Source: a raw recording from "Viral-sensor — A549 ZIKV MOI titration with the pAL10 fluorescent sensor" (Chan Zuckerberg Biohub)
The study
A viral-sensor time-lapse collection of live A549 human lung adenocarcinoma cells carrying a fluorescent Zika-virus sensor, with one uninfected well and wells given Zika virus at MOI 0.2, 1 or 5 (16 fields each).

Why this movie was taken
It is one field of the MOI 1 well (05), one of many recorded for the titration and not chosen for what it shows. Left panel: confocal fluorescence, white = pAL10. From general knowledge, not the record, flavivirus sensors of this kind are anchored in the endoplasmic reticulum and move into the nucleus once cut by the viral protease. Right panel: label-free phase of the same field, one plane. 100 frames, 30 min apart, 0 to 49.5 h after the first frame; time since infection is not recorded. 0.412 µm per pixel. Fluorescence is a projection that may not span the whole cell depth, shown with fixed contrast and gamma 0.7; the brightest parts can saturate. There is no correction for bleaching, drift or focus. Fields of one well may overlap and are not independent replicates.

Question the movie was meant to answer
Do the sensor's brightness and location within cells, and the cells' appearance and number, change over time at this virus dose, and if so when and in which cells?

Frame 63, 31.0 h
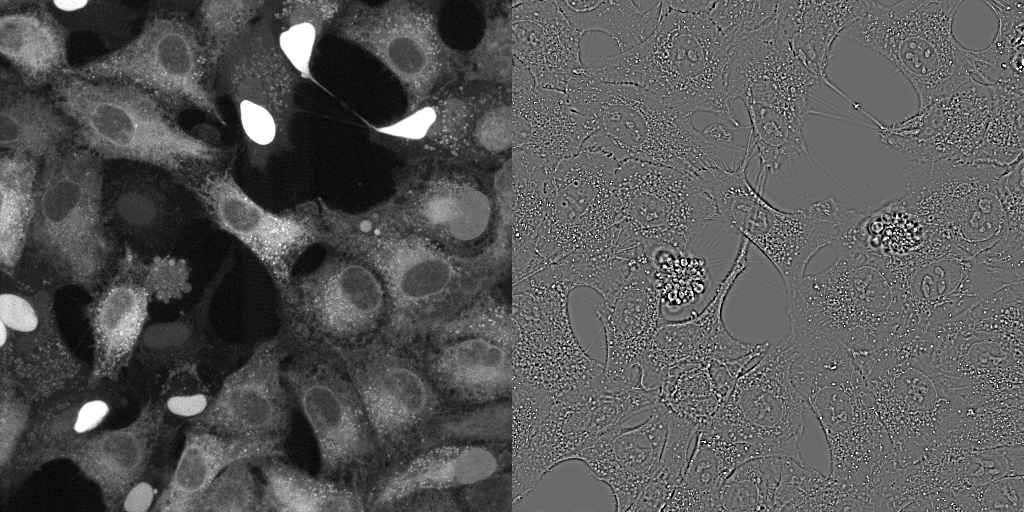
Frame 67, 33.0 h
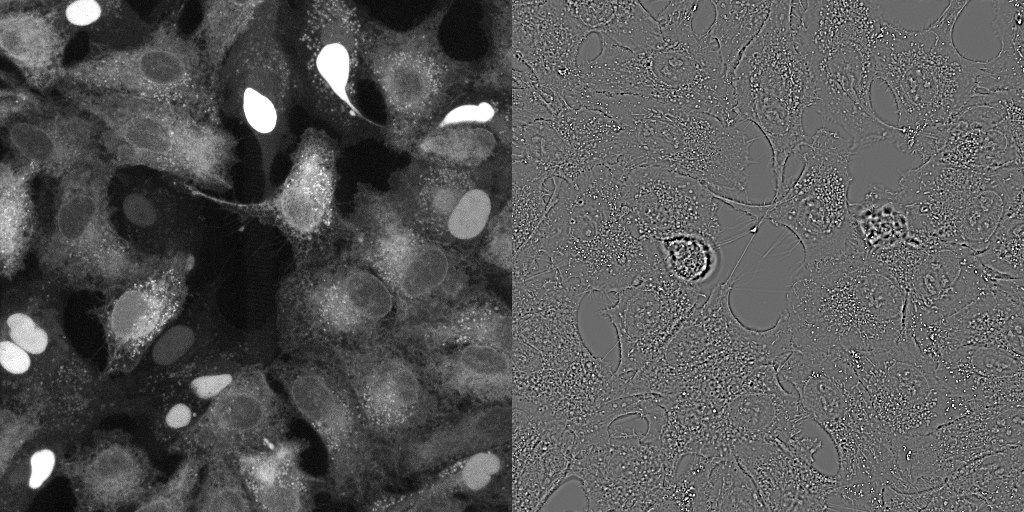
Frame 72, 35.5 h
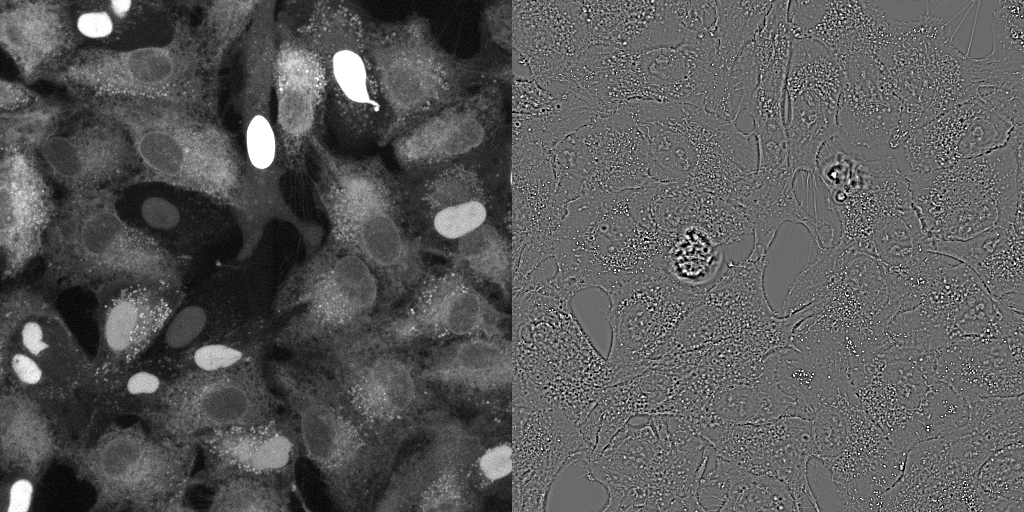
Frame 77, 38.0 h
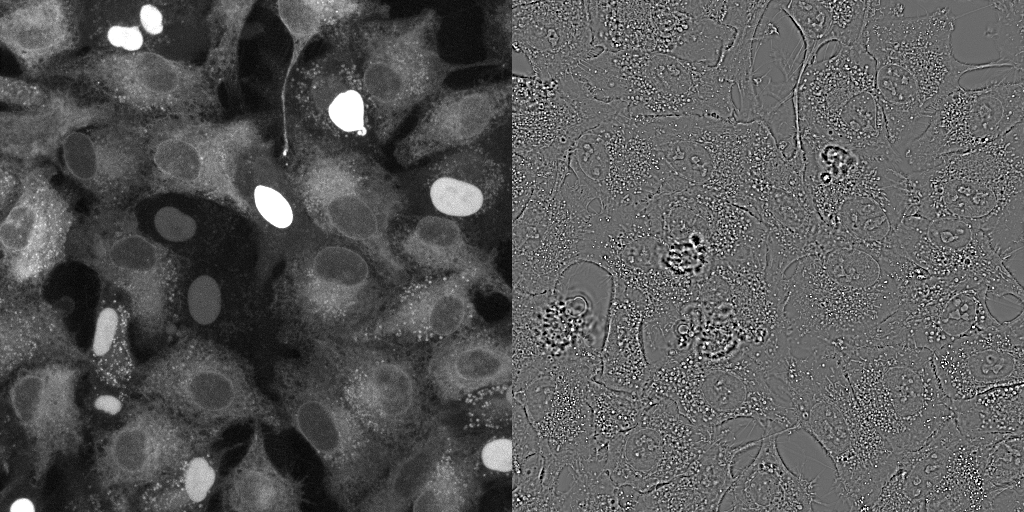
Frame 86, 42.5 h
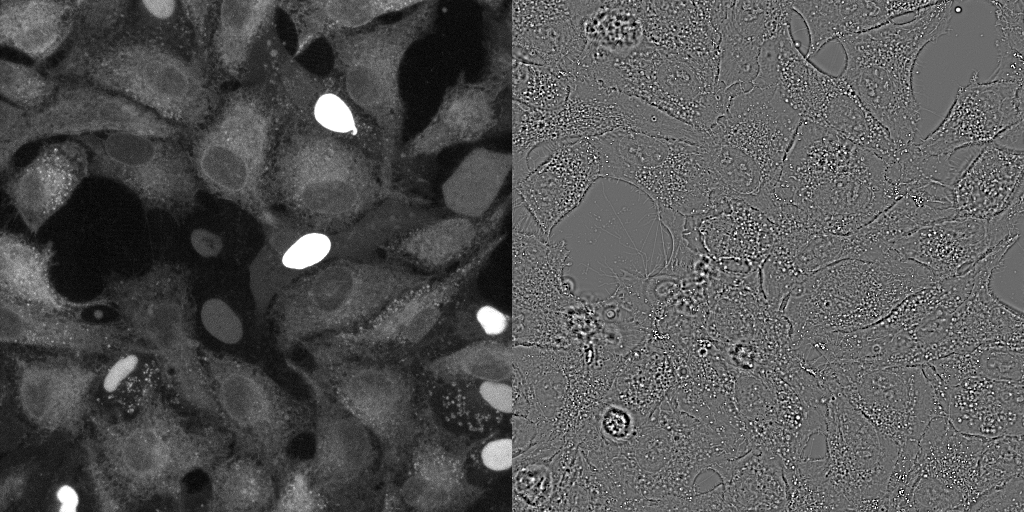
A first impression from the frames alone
Remains of a dead responder appear to be carried by, perhaps engulfed into, an uncut cell that later divides and stays uncut. Seen: in phase, the corpse formed at 30.5-31 h shrinks from a large cluster to a small granular patch. It drifts toward the upper group, and by about 38-42.5 h it overlies the uncut cell that divides at 43.5 h. A granular patch is still over that area at 46.5-49.5 h, while both daughters keep dark, rimmed nuclei. Established: epithelial cells can engulf apoptotic neighbours. Inference: the notes treat this corpse only as shrinking debris, but it may be efferocytosed cargo. If so, an A549 cell took up a protease-positive cell's remains without a visible protease response for up to about 10 h.

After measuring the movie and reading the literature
Dead cell's remains ride on a dividing neighbour
In one case, the remains of a cell that had switched on a Zika sensor moved along with a neighbouring cell and faded before that cell divided with its own sensor still off, but the movie cannot show whether the remains were swallowed or only lay on top.

The tests that would decide engulfment (z-position, membrane closure, a pH-sensitive corpse label, viral RNA in the host) cannot be run on a projection plus one phase plane. What follows is one corpse and one host cell.

A cell with a cut-sensor nucleus dies at 30.5 h and leaves a granular, refractile cluster. The reader is right that an uncut neighbour carries it, and this begins earlier than stated. The cluster abuts the neighbour soon after death, moves the same way and is drawn inward: 39 µm from the host nucleus at 34.5 h, 22 µm at 39 h, 17 µm at 43 h. Between 38.5 and 39 h it loses its large blobs in one frame. Field contrast and another corpse do not fall in step, so a whole-field focus jump is unlikely, though a local rise out of the phase plane is possible. A coarse residue then sits beside the nucleus and reaches background by metaphase at 43.5 h.

Swallowed or riding? No cup is seen. Sensor signal under the residue at frames 81-86 matches the host's perinuclear zone, while a vacuole in the same cell shows as a hole. Against that, the site was darker than its surroundings at frames 71-72, when it lay at a thin edge by a gap. A projection can hide or mimic a hole. Of three corpses followed, two stayed conspicuous: one overlying changing cell borders, and one, in another field of the same well, on a cell that divides, after looking weaker for a while. So loss of contrast alone is not digestion. Yet this residue turned finer and did not return before mitosis, which favours uptake. I put surface carriage with breakup at about 50% and efferocytosis at about 40%.

The last part of the claim fails. Granules at 46.5-49.5 h cannot be traced to the corpse: the signal is lost at mitosis, and later peaks of about 8-10 in the left daughter are matched by many spots in the field, below 15-19 for a recognised corpse. That daughter is coarser than its sister, which is one hand-outlined division.

The host and both daughters stay uncut. This does not show resistance: the window is about 10 h, infection time is unknown, and virus in the corpse was not measured. Uninfected and MOI 0.2 fields gave no corpses to compare.

The record has no paper. Engulfment of dead kin by non-professional cells, of apoptotic cells by airway epithelium and of infected neighbours by gut epithelium, and death of Zika reporter-positive cells, are already in print. What is left is one ambiguous example.

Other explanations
1. Efferocytosis, whole or piecemeal, with digestion (about 40%). For: inward movement to the nuclear side; coarse contrast 15.3 to 5.9 in 3.5 h; coarse/fine ratio 0.48 to 0.30; epithelial competence is established. Against: no cup or membrane closure seen; no hole in the sensor signal at frames 81-86; abrupt one-frame loss.
2. Nearly all debris left at 39 h and the later granules are the host's own (about 10%). For: one-frame drop; post-mitotic level is that of other cells. Against: frames 79-84 show coarser grains than the host had at frames 69-75 (perinuclear energy 4.6-5.9 before, 8.2-15.4 after). That rise is partly geometric, because the corpse came closer to the measured disk.
3. Focus or display jump at 39 h: not supported, since field contrast and another corpse did not fall in step. A local height change out of the single phase plane is not excluded and could itself give the one-step loss.
4. 'Uptake without response': untestable here, with about 10 h from perinuclear arrival, unknown infection time and neither uptake nor virus shown.

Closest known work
Nearest opened: PMC6695441 (opened at passages). Same: non-professional cells, including a lung epithelial line, engulf dead cells of the same line. Differs: heat-killed cells, no virus or sensor, no following through division.
PMC5850402 (opened at passages). Same: Zika protease reporter with nuclear GFP, live imaging, methods include A549; responders die more than neighbours. Differs: the passages returned do not report corpse fate.
PMC7448217 (opened at passages): airway epithelial cells engulf apoptotic cells; no infection, no live tracking in the passages.
PMC10837083 (opened at passages): neonatal gut epithelial cells engulf Salmonella-infected neighbours; other pathogen and tissue.
PMC8325834 (opened): leukocyte uptake by cell lines; less close.
PMC7864402 (not opened, listing): non-professional phagocytosis and cell-cycle progression; the unread lead closest to 'engulf then divide'.
Left as new: only one sensor-tracked example of a responder's remains accompanying an uncut A549 cell to mitosis, with uptake unproven.

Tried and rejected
Whole-field focus or display jump at 39 h: not supported. Hole-in-sensor test for an engulfed body: none at frames 81-86, ambiguous dip at 71-72; weak because fluorescence is a projection. Coarse/fine ratio as depth cue: falls with sinking and with fragmentation alike, not decisive. Following the corpse through mitosis: failed, background level in frame 88. Daughter asymmetry: present, hand-outlined, n = 1. Fluorescent droplets beside the dividing daughters at frames 89-91: may be a neighbour's fibre debris, not used as evidence. First two scripts failed on an import. Search for debris carried on live cells: nothing relevant.

